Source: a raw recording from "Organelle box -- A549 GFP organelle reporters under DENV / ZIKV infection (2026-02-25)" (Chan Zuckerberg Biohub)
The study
Live A549 human lung adenocarcinoma cells, each well with one GFP-tagged organelle marker, were imaged in 3D every 6 h on a spinning-disk confocal in two uninfected wells, one Dengue-infected well and one Zika-infected well. The collection allows organelles and cell shape to be compared across conditions.

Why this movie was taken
It is one of nine fields of the Zika well (D5) with GFP-tagged GOLGA2, a Golgi marker; nobody chose it for what it shows. Left: GFP, a maximum projection that may not span the cells' whole depth, gamma 0.7, brightest parts can saturate. Right: label-free phase of the same field, one plane. Only a minority of cells on this plate appear to carry the tag. No channel reports which cells are infected. Four frames, at 0, 6, 12 and 18 h after the first; filming began a few hours after virus was added, exact time and dose not given. Scale 0.352 µm per pixel. Cells can move, divide or detach unseen between frames. No correction for bleaching, drift or focus; fields of one well may overlap and are not independent replicates.

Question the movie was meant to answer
In a well given Zika virus, do the Golgi reporter signal and the cells' number, shape and texture change over 18 h, and if so, how?

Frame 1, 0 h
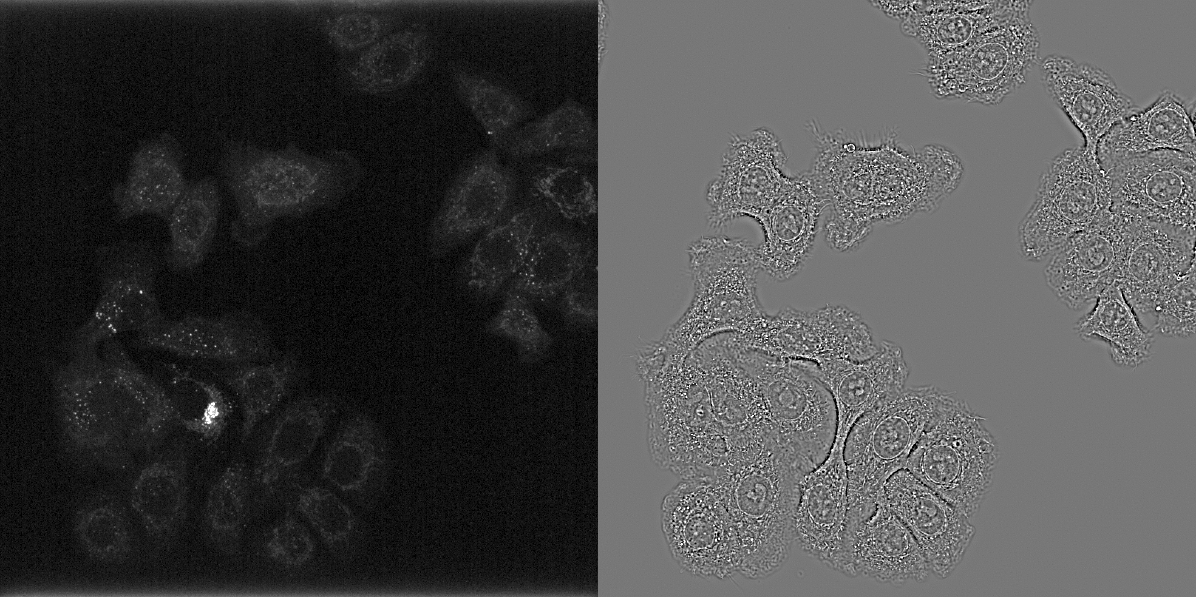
These A549 cells are lung epithelial cells growing in flat islands. Their Golgi is normally a ribbon of linked stacks gathered beside the nucleus by microtubules. GOLGA2 (GM130), a matrix protein on its cis face, helps tether vesicles arriving from the ER and keep the stacks connected. Work elsewhere shows that Zika replicates on remodelled ER membrane and sends its particles out through the Golgi, where furin cleaves prM; infected cells can later fragment their Golgi, vacuolate, round up and die. The experiment asks whether any of this appears over 18 h.

Only one cell, in the lower-left island, is clearly tagged. Its Golgi is a compact, lobed mass against one side of the dark nucleus, so it is still assembled, although saturation may hide gaps between stacks. The fainter signal around it is probably GOLGA2 off the main ribbon. The other cells show only weak haze and scattered puncta, more likely autofluorescence, perhaps from lysosomes, or very low expression than dispersed Golgi.

The roughly thirty cells look healthy: spread, mostly in contact, with visible nuclei and nucleoli and none obviously rounded. A few hours after virus addition, that fits early infection or none, and this frame cannot separate them.

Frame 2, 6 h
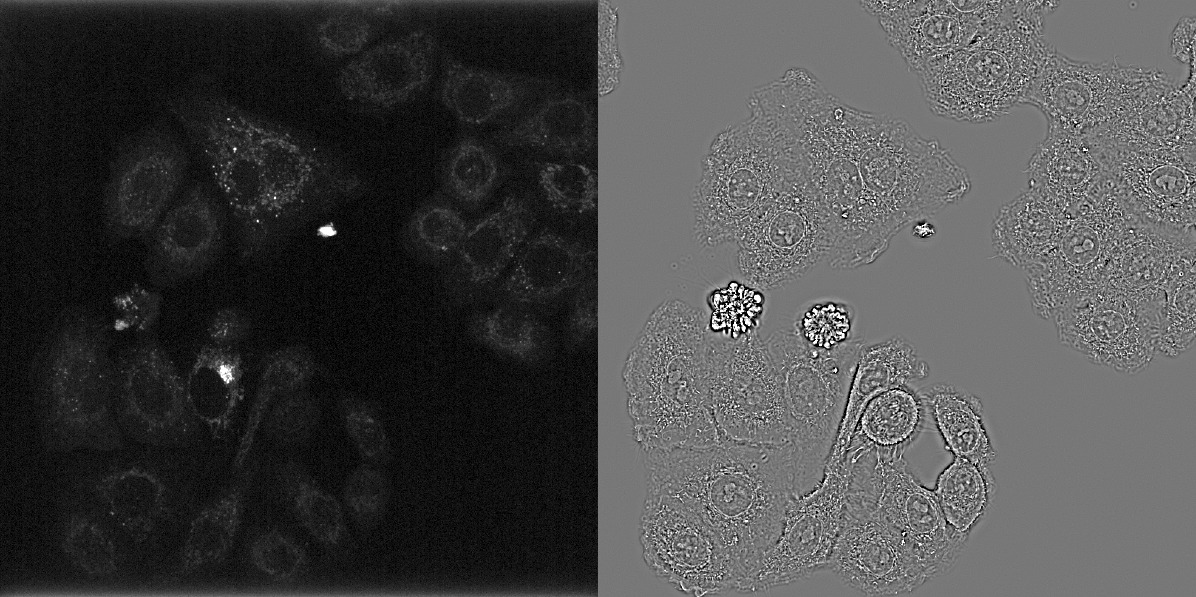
Two cells appear to have died by apoptosis while most of the epithelium keeps spreading. The pair that bridged the lower island and the upper group at 0 h is missing, and two shrunken, heavily blebbed bodies sit close to their former positions. Both cells had conspicuous puncta, but so did a flat cell of the lower island that is still alive and spread, so puncta did not single out the dying. The bodies still hold clustered GFP-channel signal, probably packed vesicles or autofluorescence rather than a recognisable Golgi. Zika killing in A549 cells is usually later, with cultures losing contact from about 24 h at one infectious unit per cell [PMC9431523], so background death is as plausible as infection.

The probable tagged cell keeps its compact GOLGA2 mass against the nucleus, now on another side, so its Golgi has moved or the cell has turned without dispersing. The upper cell with two apparent nuclei has brighter, coarser puncta around them; these could be Golgi fragments, but lysosomes or a focus change fit too.

The right-hand cells have flattened and joined the neighbouring group, and cells now cover roughly 58% of the field, up from 47%. One rounded cell in the lower island may be entering mitosis or detaching; its edge is smooth, without blebs.

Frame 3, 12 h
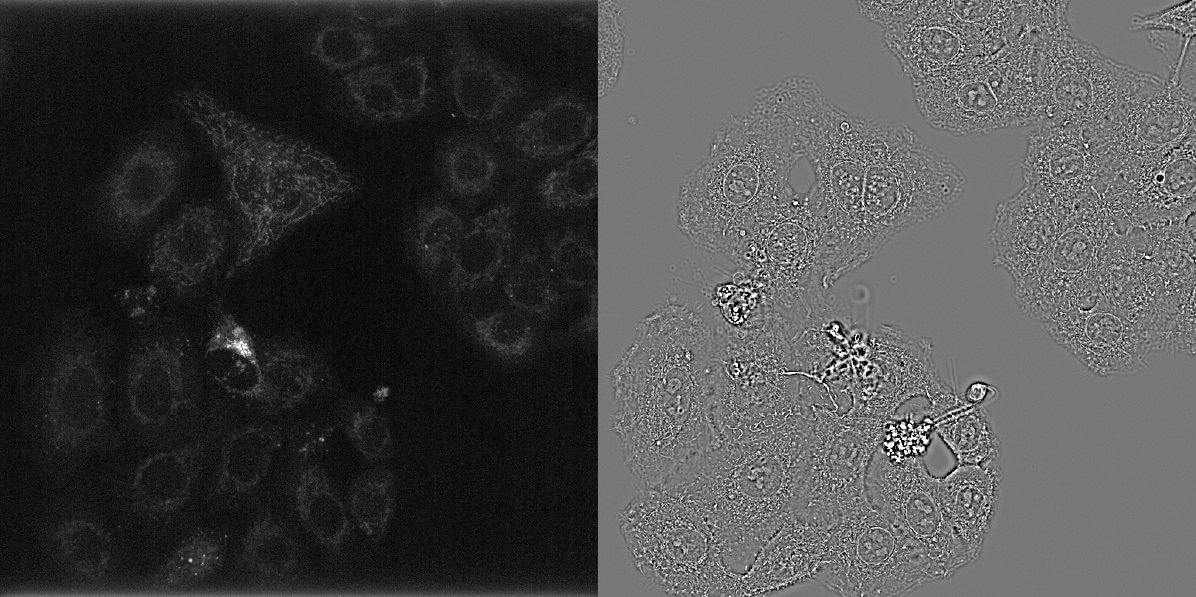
The upper binucleate cell now argues against Golgi fragmentation. Its scattered puncta have given way to fine, branching threads reaching the cell's corners, with fainter threads in several untagged neighbours. That pattern better fits mitochondria, probably through flavin autofluorescence, or ER, so the coarse grains at 6 h were more likely mitochondria or lysosomes. Whether the mitochondria elongated or a different focal depth was captured is unclear.

One of the dead bodies seen at 6 h has collapsed into an irregular vesicle cluster lying partly over the probable tagged cell, as if settling on it or being taken up. The tagged cell still gathers GOLGA2 beside its nucleus, in a broader, lumpier mass of similar total brightness. Its ribbon may be loosening or simply spread and turned, but one round spot coincides with a rounded piece of the corpse, so some lumps, and perhaps the small spots over the nucleus, may be the corpse's own signal.

The rounded cell is gone as such. A blebbed body with a stalk lies beside its old position, suggesting death, although it may have re-spread and the body be drifting remains. In the upper-right group, a cell that had one nucleus at 6 h now has two pressed together within one outline: it has probably divided its nucleus, with the daughters not yet visibly separated. Most cells stay spread, so damage remains local and cannot be assigned to Zika.

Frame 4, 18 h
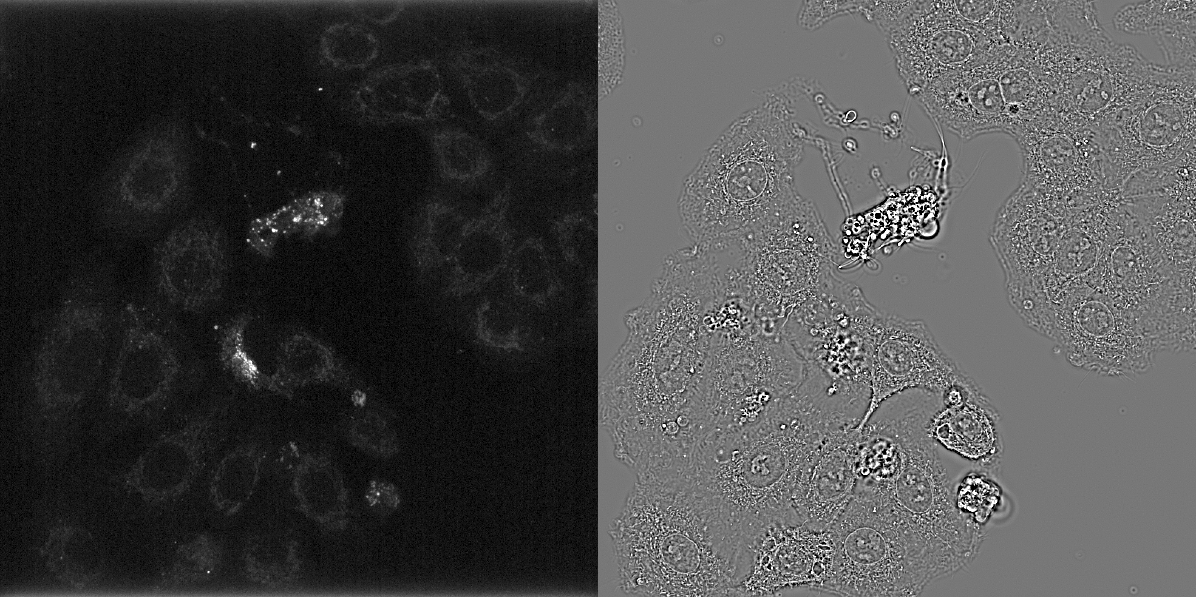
The upper binucleate cell has died. It has pulled in from its wide triangular footprint to a shrunken, blebbed body, leaving beaded retraction fibres where its corners had gripped the substrate. Its branching threads are now bright, separate grains. If those threads were mitochondria, they have probably fragmented and been crowded together, as happens in apoptosis, so these grains are not evidence of Golgi breakup. Puncta alone do not predict such a death: the flat lower-island cell that was rich in them at 0 h is still spread.

The lower island is losing cells too. At its edge, one of two neighbours that were spread at 12 h is gone and a blebbed body lies at its place, while the other has drawn in to a small, rounded, vacuolated cell. At the island's lower margin another cell has contracted and filled with vacuole-like spaces, so it may be next, though it is still attached.

The probable tagged cell still holds GOLGA2 on one side, now as a granular crescent. Its ribbon may be stretched or partly broken into mini-stacks, but it has not scattered, and the corpse that settled there by 12 h still overlaps it as a vesicle cluster. Other clusters now lie over spread cells near the earlier dead bodies, either settled or engulfed. The paired nuclei in the upper-right group remain together in one outline, so that cell may have failed to divide its cytoplasm. Most cells remain spread, and nothing in this field ties the losses to Zika.

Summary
The Golgi of an A549 cell is held beside the nucleus by microtubules, and GOLGA2 helps tether incoming vesicles and link the stacks. Zika replicates on ER membrane and exports particles through the Golgi; in other cell types GOLGA2 disperses by 48 h of infection [PMC8648732]. In the one probable tagged cell, GOLGA2 was a compact mass beside the nucleus at 0 and 6 h, broader and lumpier at 12 h, and a granular crescent at 18 h: rearranged, never scattered, with similar total brightness.

Around it the epithelium spread, from about 47% of the field to 67%, and the upper and lower islands closed most of the gap left by a lost bridging pair. About five cells were probably lost: that pair by 6 h, a rounded cell by 12 h, and by 18 h an edge cell of the lower island and the upper binucleate cell. The last carried coarse puncta at 6 h and branching threads at 12 h, probably mitochondria, before collapsing among retraction fibres. One cell went from one nucleus at 6 h to a pair at 12 h that stayed together at 18 h.

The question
Partly. The reporter loosened modestly in one cell, but rotation, saturation and an overlying corpse contribute, and tagged cells in an uninfected field show similar granular crescents and even rings, so this is no sign of infection. Weak signal elsewhere cannot be read as Golgi. Shape and texture changed clearly: most cells spread, a few shrank and blebbed (6, 12 and 18 h), and vesicle clusters appeared over spread cells (12 and 18 h). Spreading is not special to this well: three uninfected fields went from 51–61% to 75–87% cover. Blebbed corpses accumulated here and in two other Zika fields but none was evident in those three uninfected fields. That hints at a difference between wells, but there is one Zika well, infection is unmarked, and the earliest deaths precede the usual decline from about 24 h [PMC9431523], so virus is not shown to be the cause.

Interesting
1. Neighbours may be engulfing dead cells. Three corpses can be followed by position into flatter vesicle clusters over spread cells, the first by 12 h. Airway epithelial cells can ingest apoptotic cells [PMC7448217]. One corpse's GFP-channel signal fell by about half between 6 and 12 h, as acidic digestion might cause, but another's did not fall between 12 and 18 h. Settled debris remains possible, and uninfected cells also carry clustered droplets. Moderate to low confidence; test with a pH-sensitive dye on dying cells, lysosome staining and z-stacks.

2. The binucleate cell's threads became bright grains as it died, as expected if mitochondria fragmented, and a shrunken, blebbed cell in another Zika field also held bright grains. The threads are probably not a warning sign, because fainter ones occur in surviving untagged cells with and without virus. Low to moderate confidence; test with a mitochondrial dye, a caspase reporter and imaging every 10 minutes.

3. Corpses were evident only in the Zika fields examined. This could reflect infection, or a well that was sparser or stressed. Low confidence; test by counting deaths in replicate wells matched for density, with a stain for viral protein at the end.

